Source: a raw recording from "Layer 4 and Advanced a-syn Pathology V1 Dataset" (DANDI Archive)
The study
Alpha-synuclein preformed fibrils, which seed Lewy-like aggregates, were injected into mouse primary visual cortex (V1). Neuronal calcium was then imaged there in living mice: in layer 4 at 3-6 months in one mouse line, and at an advanced stage, 11-13 months, in Thy1-jRGECO1a mice.

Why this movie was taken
It is one recording of many, from the advanced-stage group, and was not chosen for what it shows. Mouse 1218 was imaged by two-photon 12 months after injection; the file does not say whether it received fibrils or was a control. jRGECO1a, a red calcium indicator in excitatory neurons, brightens when they fire; it does not label aggregates. The run is labelled DG, read as drifting gratings; stimulus times are not stored. Left: fluorescence, fixed contrast. Right: same field, rise above each pixel's 30th percentile in this clip, 0% black to +21% white; fine speckle is noise, embossed edges are tissue motion. The clip lasts 59.6 s (150 frames, about 0.4 s apart), raw frames 715-1314 of 1500 at 10 Hz, four averaged per frame, rigidly aligned and smoothed in time and space, so brief or faint events are blurred. Bleaching is uncorrected. Scale is not recorded; the view may be rotated or mirrored.

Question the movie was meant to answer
Where and when, if at all, does calcium signal change in this field during the visual stimulation run?

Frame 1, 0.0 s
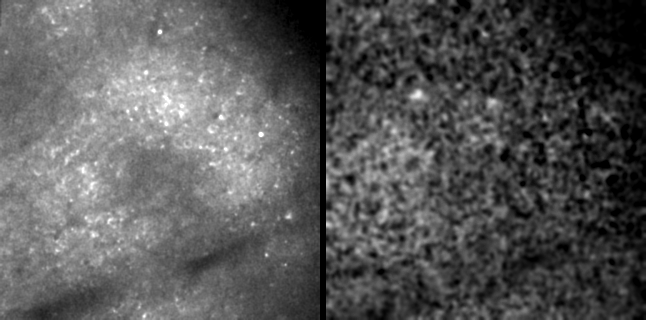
This is primary visual cortex of a living mouse, where excitatory neurons carry jRGECO1a in their cell bodies and in the dense mesh of dendrites and axons between them, the neuropil. When a neuron fires, calcium enters through voltage-gated channels, binds the indicator and brightens it. Clearance is quick: in anaesthetized Thy1-jRGECO1a mice the V1 signal halved about 0.1-0.2 s after a grating response ended [PMC6181368], so at 0.4 s per averaged and smoothed frame even a brief burst is spread over two or three frames. In mouse V1, drifting gratings normally drive sparse subsets of cells tuned to orientation and direction, while the neuropil reports pooled local input. The run asks whether such activity appears in this aged cortex; whether this animal has synuclein pathology is unknown.

The neurons and neuropil form a patchy, granular field, with many small ring-shaped somata whose nuclei exclude the indicator. The elongated dark bands are probably shadows of blood vessels. The small, very bright puncta are probably jRGECO1a held in lysosomes, which is known from these mouse lines [PMC6181368]; lipofuscin is also plausible at this age, and neither can be read as aggregates.

Activity is sparse at this moment. One compact, soma-sized spot stands clearly above its baseline, probably a firing neuron, with a weaker candidate nearby. The neuropil beside the dim central zone is slightly and diffusely raised, which could be weak population activity, but a single frame cannot separate that from bleaching or a small focus shift. Without stimulus times, neither can be called a visual response.

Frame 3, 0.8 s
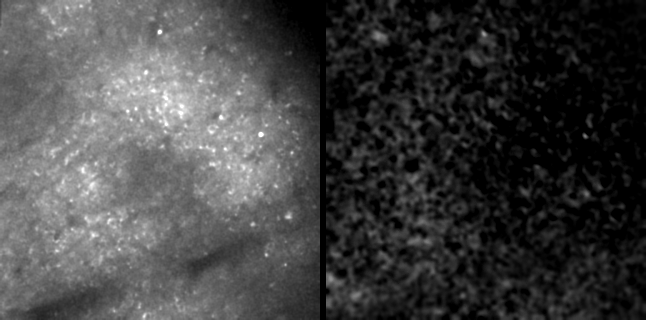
The active cell has gone quiet and the neuropil signal has fallen with it. The soma-sized spot loses about half its excess by 0.4 s and nearly all of it by 0.8 s, as does its weaker neighbour. That is compatible with a brief burst ending, as calcium is pumped out and jRGECO1a releases it, although the spike itself came before the clip or at its very start.

The diffuse neuropil signal sinks over the same 0.8 s across almost the whole field, lingering faintly on the side that was raised before. The fall, about 4% in raw fluorescence, is too fast for bleaching, which I offered earlier as an explanation. It is more like shared synaptic and dendritic activity subsiding, as happens when cortical population activity wanes. Small embossed edges at the bright puncta show that the tissue sits slightly off its average position, but the offset hardly changes while the signal falls, so it does not explain the fall.

Two faint patches now appear near the upper margin. They could be newly active cells, but are too weak to call yet.

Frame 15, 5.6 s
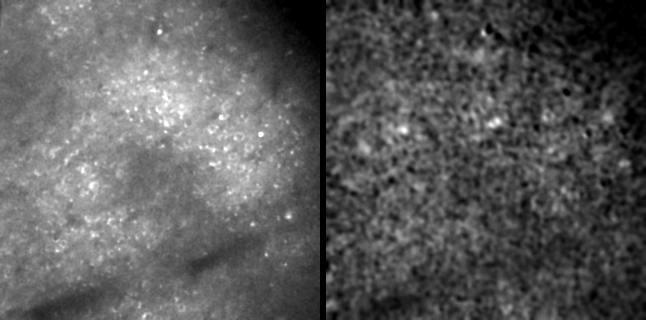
The cortex passes from a quiet spell into a field-wide rise. Neuropil signal keeps sinking until about 2.8 s, interrupted only by a brief spot at 1.6 s, possibly one cell's short burst. A first, partial rise comes at 3.6-4.0 s with a weak soma-sized patch above the dim central zone, which fades by 4.4 s. By 4.8 s signal climbs across nearly the whole field, and at 5.6 s several scattered, soma-sized spots stand out, one of them a stronger, renewed signal at or right beside that patch.

A rise within about a second, with individual cells emerging from it, suits shared excitatory input recruiting neuropil and a sparse set of neurons, whether grating-driven, spontaneous or linked to arousal. A bright punctum has a paired bright and dark edge, so the tissue is slightly displaced sideways, but that offset is steady through the rise, and the fine pattern of somata and puncta brightens far less than the diffuse signal between them. Movement is therefore a poor explanation for the field-wide gain.

One of the upper patches I flagged at 0.8 s coincides with that punctum, so it is better read as motion than as a newly active cell.

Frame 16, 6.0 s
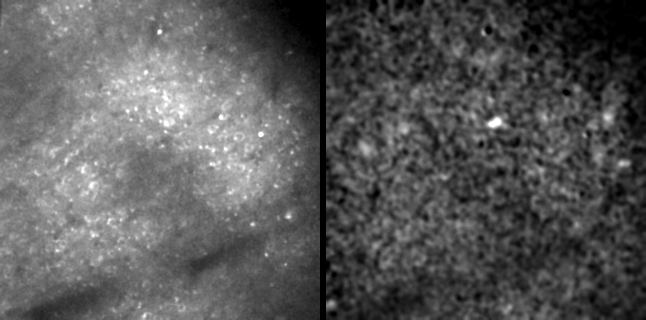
The neurons are now diverging: one site goes on accumulating calcium while a nearby cell begins to fall. The patch above the dim central zone exceeds the top of the display range (21% above its baseline), and the same place brightens in raw fluorescence. It had faded to background between 4.0 and 4.8 s, so this is a second event that has grown for about 0.8 s, compatible with a burst or a short run of spikes. Its elongated, two-lobed shape could be two neighbouring neurons or one soma with a thick dendrite.

The compact spot to one side of it loses roughly a third of its excess, probably a brief burst ending, whereas a broader, weaker patch beyond it holds and two spots near the opposite margin strengthen further.

The neuropil stays raised or eases slightly. The tissue offset seen at the bright punctum would change this site by less than 1%, so firing is the better reading. Whether a grating drove it remains unknown.

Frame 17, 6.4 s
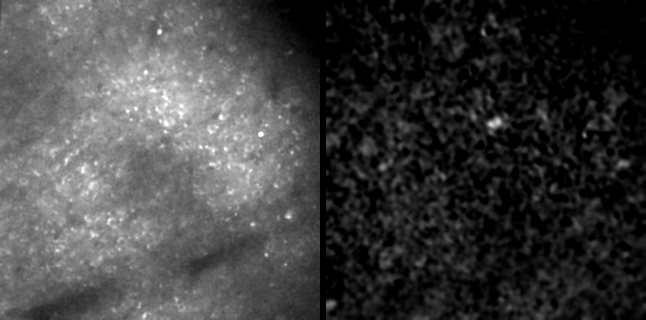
The cortex drops out of its shared raised state within 0.4 s, while the strongest site stays active against a much quieter background. The neuropil signal falls across nearly the whole field at once, by about 4.5% of raw fluorescence. Since the jRGECO1a signal can halve in 0.1-0.2 s in this kind of mouse [PMC6181368], a drop this quick is what waning shared input would give. Somata and puncta keep their positions and almost all of their contrast as the diffuse signal between them falls, which argues against tissue moving in depth, or blood absorbing the light, as the main cause.

The patch above the dim central zone falls back within the display range but still stands well above its surroundings, so calcium there probably remains high. Because it was clipped at 6.0 s, its loss is only partly measurable on the display. Its two lobes are now clearer: two adjacent neurons, or cytoplasm on either side of one nucleus.

Of the two spots near the opposite margin, one largely fades and the other persists weakly; the compact spot beside the two-lobed site is gone, and the broader patch has nearly merged with background.

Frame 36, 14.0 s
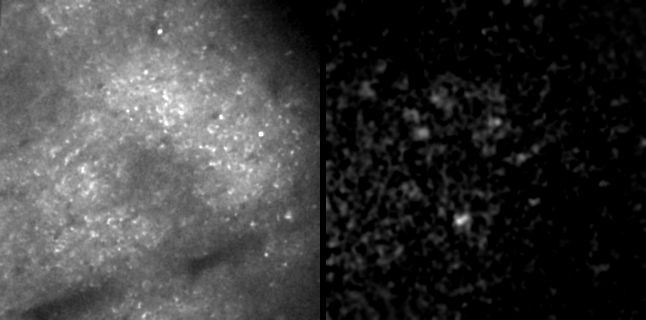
Different neurons take turns, each active only briefly. The two-lobed site above the dim central zone is back near background by 7.2 s. At 10.0-10.4 s a loose cluster of soma-sized spots brightens around it, with others to one side; most are gone by 10.8-11.2 s. These local gains are probably firing cells, perhaps sharing excitatory input, since they peak within one frame of each other.

At 12.8 s signal rises across the field with one strong spot toward the upper margin, but both fade by 13.6 s. A patch at the lower corner is strong at 10.0 s and again at 11.6-12.8 s, and is joined by a neighbour on the frame edge at 12.8 s. Tissue displacement would change these places by about 1%, far less than their 25-30% gains, so they are probably neurons cut by the frame edge.

At 13.6 s a new compact spot stands out across the dim zone from the two-lobed site and is still strong at 14.0 s. Another is raised beside the cluster, and the two-lobed site is raised again at 14.0 s, suggesting renewed firing. Neuropil falls below baseline mainly on the bright flank and toward the upper margin, while somata there keep their pattern, so the unevenness more likely reflects regional input than tilt. No grating rhythm can be inferred.

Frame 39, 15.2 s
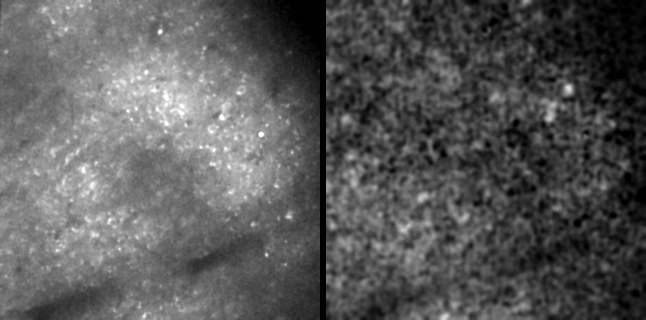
The cortex climbs back into a field-wide raised state over about 1.2 s while the active cells change again. The compact spot across the dim zone loses most of its excess by 14.4 s, as expected when a brief burst ends and calcium is cleared. Of the spots above the dim zone, one fades equally fast, while the two-lobed site strengthens to a peak at 14.4 s before sinking by 15.2 s.

Two neighbouring sites on the bright flank then emerge, one by 14.8 s and the second by 15.2 s. Both match somata that brighten in raw fluorescence, one clearly ring-shaped, so these are probably excitatory neurons firing in close succession.

Neuropil signal rises in every frame, most strongly on the side opposite that pair. This stepwise build-up fits growing shared synaptic input, perhaps grating- or arousal-related. The tissue also slips sideways by a small fraction of a soma during the climb, enough to mark the edges of bright puncta, but such a slip leaves the field-wide average unchanged, and the fine pattern of somata gains far less than the diffuse signal.

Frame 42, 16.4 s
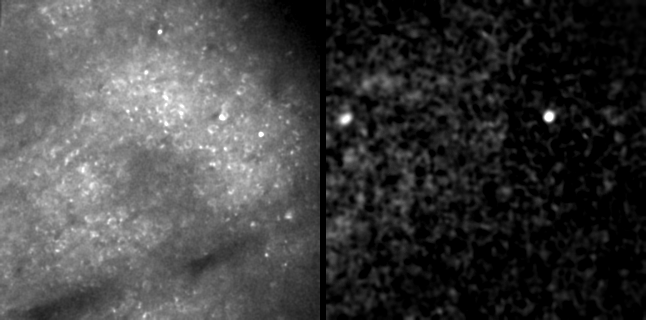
Two widely separated neurons now fire strongly together while the shared raised state collapses around them. By 15.6 s the lower cell of the bright-flank pair and a soma near the opposite margin, only faintly raised at 15.2 s, both exceed the display range, and they peak at 16.0 s, the marginal soma at about 46% above baseline and the flank cell at about 32%. By 16.4 s both have lost roughly two-fifths of that, as expected if firing slows and calcium begins to clear. The marginal soma, barely visible at 15.2 s, emerges in raw fluorescence too. Their near-synchronous onset could reflect common input or similar tuning, but one coincidence cannot show this.

The upper cell of the pair loses about half its excess by 15.6 s and is quiet by 16.0 s. A short extension of the lower cell, perhaps a dendrite or neighbouring soma, fades by 16.0 s.

Neuropil signal falls first on the bright flank and lower field, lingering beside the marginal soma. Somata on both sides keep their pattern as this happens, so the uneven fall reads better as input waning region by region than as tilting tissue.

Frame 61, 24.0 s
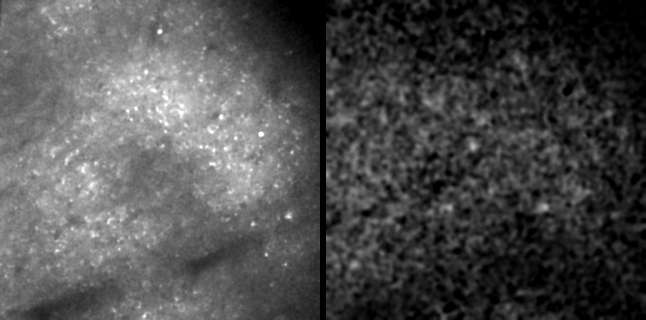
The cortex sinks into its quietest state so far, then recovers, with neurons firing in separate bouts around the trough. Both strongly active cells fall to near background by 16.8 s, within 0.4 s of their shrinking, so their calcium clears quickly. A new spot near the upper margin replaces them, peaks at 17.2-17.6 s and is gone by 18.4 s, probably one cell's short burst. A site on the upper bright flank is raised at 17.2-17.6 s and again at 19.6-20.0 s, suggesting repeated firing.

At 18.8-19.6 s at least five scattered neurons, from the upper margin to the lower flank, rise and fall nearly together as neuropil rises modestly, which fits a shared input. One lower-margin site brightens alone at 21.2-21.6 s.

Neuropil signal then sinks to a floor at 22.4 s, below baseline almost everywhere, and climbs by 24.0 s. Recovery rules out bleaching as the main cause, and fixed bright puncta hardly dim in the trough, which argues against blood absorption, so waning and returning shared input fits best.

As the recovery begins, one soma-sized site on the lower bright flank fires strongly, reaching about 29% above baseline at 23.2 s and fading by 24.0 s.

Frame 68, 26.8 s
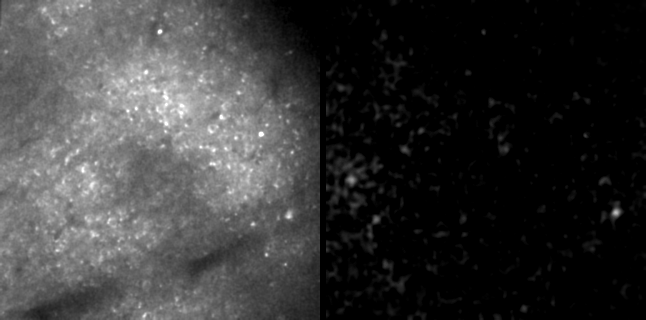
Neurons in the upper cortex fire in relay, then the shared signal collapses. The lower-flank site is lost in background by 24.4 s. A compact upper site then brightens at 24.8 s and is quiet by 25.6 s; it is the cell that fired at 17.2-17.6 s, so it is active repeatedly. By 25.2-25.6 s a soma-sized spot near the upper margin and a tapered one beside the dim central zone are strong. Another upper neuron, faintly raised since 24.8 s, peaks at 26.0 s. All three weaken by 26.4 s, as expected when bursts end and calcium clears, probably in different excitatory cells; the taper could be a proximal dendrite. A spot on the frame edge near the lower corner flares again at 24.8-25.6 s; the tissue is nearly still then, so a neuron cut by the edge is likelier than motion.

Neuropil signal falls first on the bright flank, then almost everywhere by 26.8 s, while somata and puncta keep their pattern, consistent with waning input. Against that fall, a structure beyond the lower bright flank, always bright in raw fluorescence, stays raised by up to 18%. Displacement would account for only 1-2% of that, so firing is likely.

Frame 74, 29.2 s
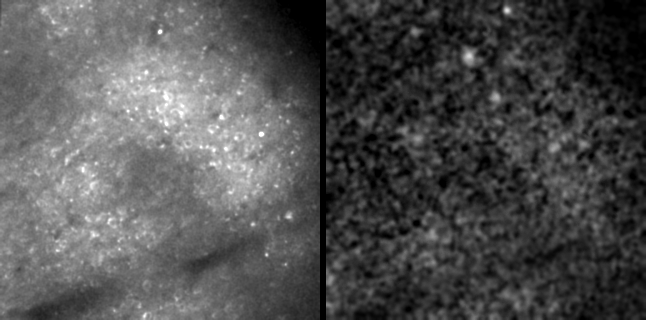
The cortex leaves its trough in two steps, while separate neurons take brief turns firing. After an equally quiet 27.2 s, neuropil signal rises by 27.6-28.0 s, first in the upper field and bright flank. It drops back by 28.4 s, lingering in the lower field, then surges almost everywhere at 29.2 s.

A compact site at the lower edge of the dim zone brightens at 27.6 s and fades by 28.0 s. A neighbour farther from that zone and a marginal site then strengthen through 28.4 s, as neuropil falls, and fade by 28.8 s. Local bursts explain these better than a field-wide shift. Two upper sites emerge at 28.8 s and strengthen by 29.2 s, joined by a weaker third. The stronger of them is the cell that fired at 17.2 and 24.8 s, now active for the third time.

The surge is probably renewed shared input, because the pattern of somata stays fixed and equally sharp as the diffuse signal climbs. The structure beyond the lower flank, weak by 27.2 s, is probably clearing its calcium.

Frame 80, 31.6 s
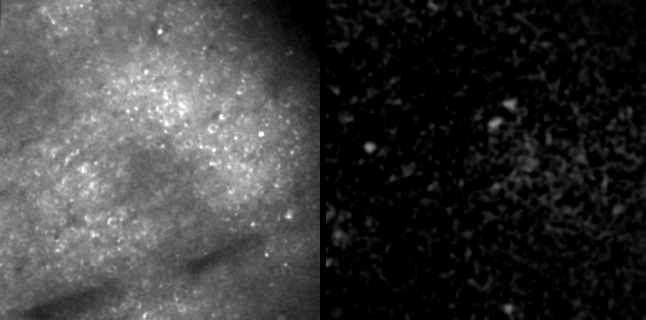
Excitatory neurons pass activity across the field while the shared signal twice falls away. Of the upper sites from 29.2 s, the strongest weakens by 29.6 s just as the third intensifies. That third cell outlasts a sharp neuropil drop at 30.0 s and is lost by 30.4 s, compatible with a brief burst and calcium clearance.

A soma opposite the bright flank emerges at 30.4 s with an irregular outline, exceeds the display range at 30.8 and 31.2 s, and shrinks to a compact spot by 31.6 s. A burst or short run of spikes is likely; the early extension may be a proximal dendrite. A smaller neighbour, the tapered site of 25.6 s, lasts only through 30.8 s, and the marginal soma of 15.6-16.0 s is weakly raised at 30.8-31.2 s. Two adjacent sites above the dim zone rise in succession, at 30.8 and 31.2 s, the second being the two-lobed site, and remain active at 31.6 s.

Neuropil signal rebounds by 30.8 s, mostly in the upper field, then collapses by 31.6 s, lingering on the bright flank. With an indicator this fast, waning shared input can produce such drops, and the somata show no displacement. A lower-edge spot rises at 30.8-31.2 s by more than motion would give, so it too is probably a cell.

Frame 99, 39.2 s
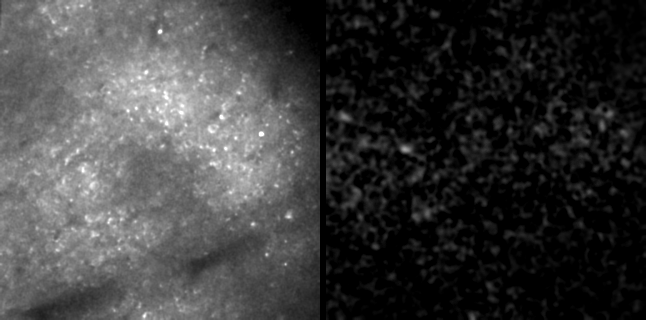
The cortex spends most of this interval near its floor, with one neuron active through the trough before the shared signal briefly returns. By 32.8 s the opposite-margin soma and the pair above the dim zone are quiet, so their calcium has probably cleared. Neuropil is weakly raised then, chiefly in the upper field, but sinks below baseline almost everywhere by 34.0 s.

An upper-margin cell, distinct from the bright punctum and also active at 18.8-19.2 s, is raised at 32.4-33.2 s, weaker at 34.0 s, strongest at 34.8 s and silent by 36.0 s. Since its second peak comes when its surroundings are dark, repeated bursts are likelier than a field-wide shift.

A single site in the lower field brightens at 35.6-36.4 s; otherwise activity stays minimal through 38.0 s, with only faint signal on the bright flank. At 38.8 s neuropil rises across mid-field, with a compact spot between the dim zone and the opposite margin and a weaker signal at the marginal soma that fired at 15.6-16.0 s. Both cells and neuropil are already easing by 39.2 s. Brief shared input could drive this.

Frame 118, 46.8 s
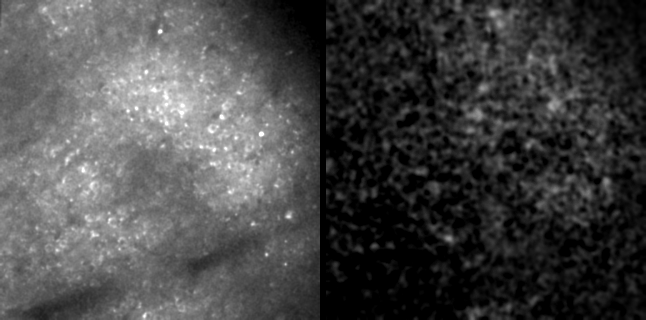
The cortex runs through three separate raised states, then its deepest trough since 22.4 s, and partly recovers, while the active neurons keep changing. Neuropil signal surges at 40.0-40.4 s with a scatter of soma-sized spots in the upper field, probably several cells recruited together. It falls back, then rises again at 41.6-42.0 s, strongest opposite the bright flank, where a mostly different set of neurons peaks together at 42.0 s; one of them is the mid-field cell from 38.8 s. By 42.8 s signal has collapsed almost everywhere. It rebounds at 43.2-43.6 s, strongly in the lower field, while a pair near the upper margin brightens.

At 44.0-44.4 s neuropil falls below baseline again, yet a compact lower-corner site, already active at 42.0 s, is intense, and another soma-sized spot stands nearby. Both fade by 45.2-45.6 s. The corner site reaches about 44% above baseline, where displacement would give about 1%, so firing is the better reading.

The field is almost dark at 46.0 s. By 46.8 s signal returns mainly in the upper field and flank, with only weak spots. Shared input that waxes and wanes within about a second would look like this, and the cells peak with it.

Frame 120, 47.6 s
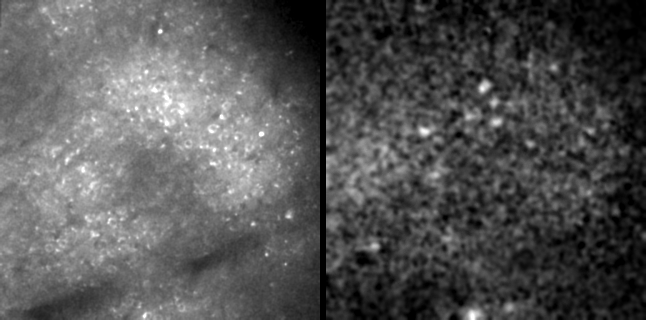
The cortex swings back into its shared raised state within 0.4 s, and a small group of excitatory neurons above the dim central zone becomes active with it. Neuropil signal jumps most opposite the bright flank, where it had been near or below baseline at 46.8 s, and remains high there at 47.6 s. Within the group, four soma-sized sites, including the two-lobed one, jump together at 47.2 s and stay raised at 47.6 s with only small differences. A separate cell toward the raised side, the tapered site of 25.6 s, intensifies slightly longer. Such near-simultaneous onsets, together with the neuropil, suit recruitment by common excitatory input.

A soma-sized site in the lower field, visible since 46.8 s, weakens by 47.6 s, compatible with a burst ending. A compact lower spot beyond it rises by about 25% and eases with the others. The lower-margin site overlies a structure always bright in raw fluorescence, but displacement would account for only about 2% of its rise, so both spots are probably firing cells. The tissue is nearly still across the jump, so movement does not explain it.

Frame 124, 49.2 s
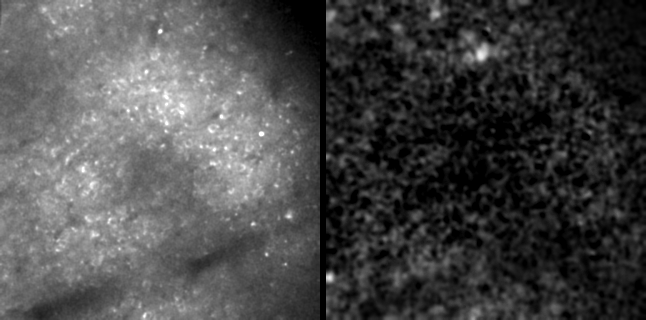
The cortex leaves its shared raised state gradually over about 1.2 s, and firing appears to pass from the group above the dim central zone to a site nearer the upper margin. The separate cell beside the group loses much of its excess by 48.0 s and is gone by 48.4 s. One lower neighbour is gone by 48.4 s, while the uppermost cell declines stepwise and is lost by 49.2 s. That tail is longer than indicator decay alone would leave, so some firing probably continues. The lower-margin site peaks at 48.0 s, after the group, and fades through 48.8 s, which supports transient firing there rather than edge motion.

A new site, distinct from the bright punctum, is faint at 48.4 s and strengthens through 49.2 s beside a weaker companion. It grows while mid-field darkens, so one or two newly firing neurons are likely. A frame-edge site near the lower corner, active at 12.8-13.6 and 24.8-25.6 s, also returns at 48.8-49.2 s.

Neuropil signal lingers opposite the bright flank until 48.4 s, then mid-field becomes darkest as the upper margin rises slightly. Waning shared input fits, with the lower field staying moderately raised.

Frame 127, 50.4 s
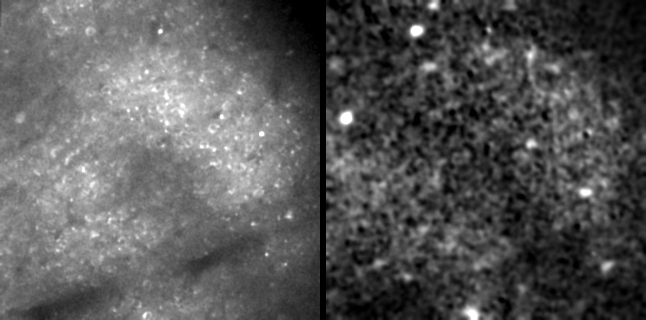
Several widely separated excitatory neurons switch on in quick succession as the shared signal builds again. By 49.6 s, two cells near the margin opposite the bright flank, one on the flank and one at the extreme upper margin are raised. By 50.0 s all four exceed the display range, and the upper marginal cell emerges in raw fluorescence as a soma; it is the soma that fired at 15.6-16.0 s. It and the flank cell hold through 50.4 s. The lower marginal cell has lost about half its excess by then, compatible with a brief burst. Another upper soma, moderately raised at 50.0 s, saturates at 50.4 s and shows as a ring in raw fluorescence, strong evidence for calcium entry there. It is the upper-margin cell of 32.4-35.2 s, firing again. The earlier upper pair strengthens to 50.0 s and fades at 50.4 s.

Neuropil signal rises first opposite the flank, then on the flank itself, so shared input probably recruits both neuropil and cells. Dark spots at bright puncta show a small sideways displacement, far too little to produce these gains. The lower-margin site returns too, by several times what displacement would give, so firing is likely there.

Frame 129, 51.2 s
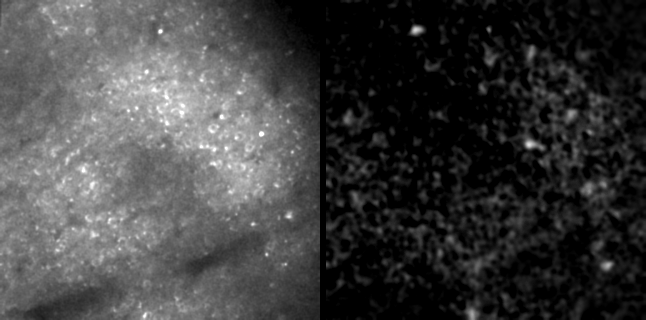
The neurons recruited around 50 s switch off one after another as the shared raised state collapses. The flank cell loses most of its excess by 50.8 s although neuropil around it stays raised, so the end of its own burst explains this better than a field-wide drop. The upper marginal soma begins to shrink at 50.8 s and keeps less than half of its excess by 51.2 s, when it has also nearly faded from raw fluorescence. The upper ring-shaped soma stays strong through 50.8 s and weakens only at 51.2 s. These staggered declines suggest that each cell stops firing at its own time and its calcium then clears, though clipping hides the early part of the decay.

A site at the inner edge of the flank instead strengthens at 50.8 s, against the falling background, and persists at 51.2 s, so local firing is likely.

Neuropil signal falls first in the upper field opposite the flank and lingers on the flank and lower field, as shared input wanes unevenly. The lower-margin site fades with it. A spot beyond the lower flank peaks at 50.8 s at about 32% above baseline and persists; displacement would not brighten it at all, so it is probably a firing cell.

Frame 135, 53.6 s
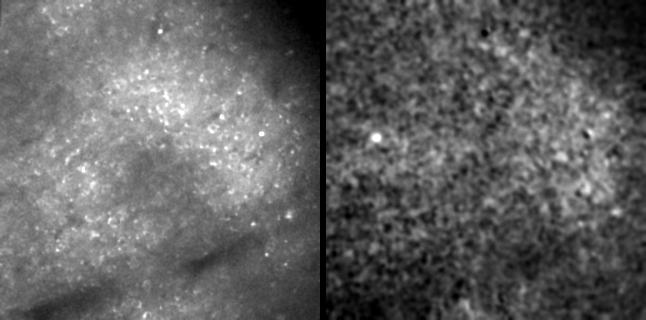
The cortex passes through a partial rise and a deep trough before surging into a shared raised state, with different neurons active in each phase. The inner-flank cell loses most of its excess by 51.6 s, so its burst has probably ended. A lower-flank site, at or right beside the flank cell of 50 s, and the two-lobed site above the dim central zone then stand out, clearest together at 52.0 s; both weaken by 52.4 s and are largely gone by 52.8 s. A compact site opposite the flank appears at 52.4 s as neuropil collapses and is equally strong at 52.8 s. Its appearance against that fall makes local firing likely.

Neuropil signal recovers by 53.2 s and jumps by 53.6 s to its highest level in the clip, most strongly on the flank and in the upper field. A soma-sized site near the opposite margin simultaneously exceeds the display range, probably a neuron firing strongly. Returning common input could recruit both. Dark spots at two bright puncta show a slight sideways offset, but this does not change through the surge and cannot raise the field as a whole.

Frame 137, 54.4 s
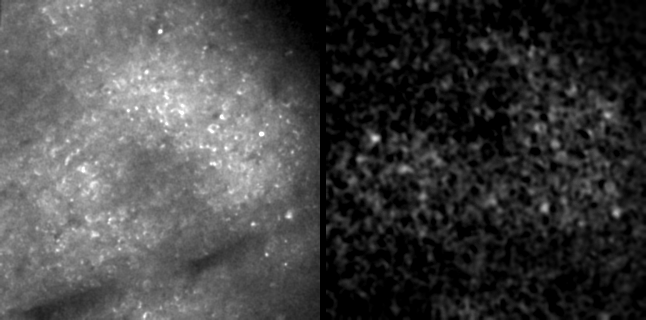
The cortex holds its shared raised state through 54.0 s, then loses most of it within 0.4 s, the sharpest fall of the run so far, while a few neurons outlast it. The soma near the margin opposite the bright flank stays beyond the display range at 54.0 s and shrinks to a weaker spot by 54.4 s, as expected if firing stops and calcium begins to clear. On the lower flank, beside the dim central zone, a compact site emerges at 54.0 s and remains distinct as its surroundings darken; it is the cell that fired strongly at 23.2 s. An outer-flank site peaks at 54.0 s and weakens with the field. The always-bright structure beyond the lower flank also rises to about 27% and then declines as it did at 26.8 s; displacement would give only about 4%, so it probably fires.

Neuropil signal falls most completely in the upper field and above the dim zone, lingering around the marginal soma and on the flank. Shared input is probably waning: the drop, about 5% of raw fluorescence, is not too quick for this indicator, and somata and puncta keep their pattern throughout.

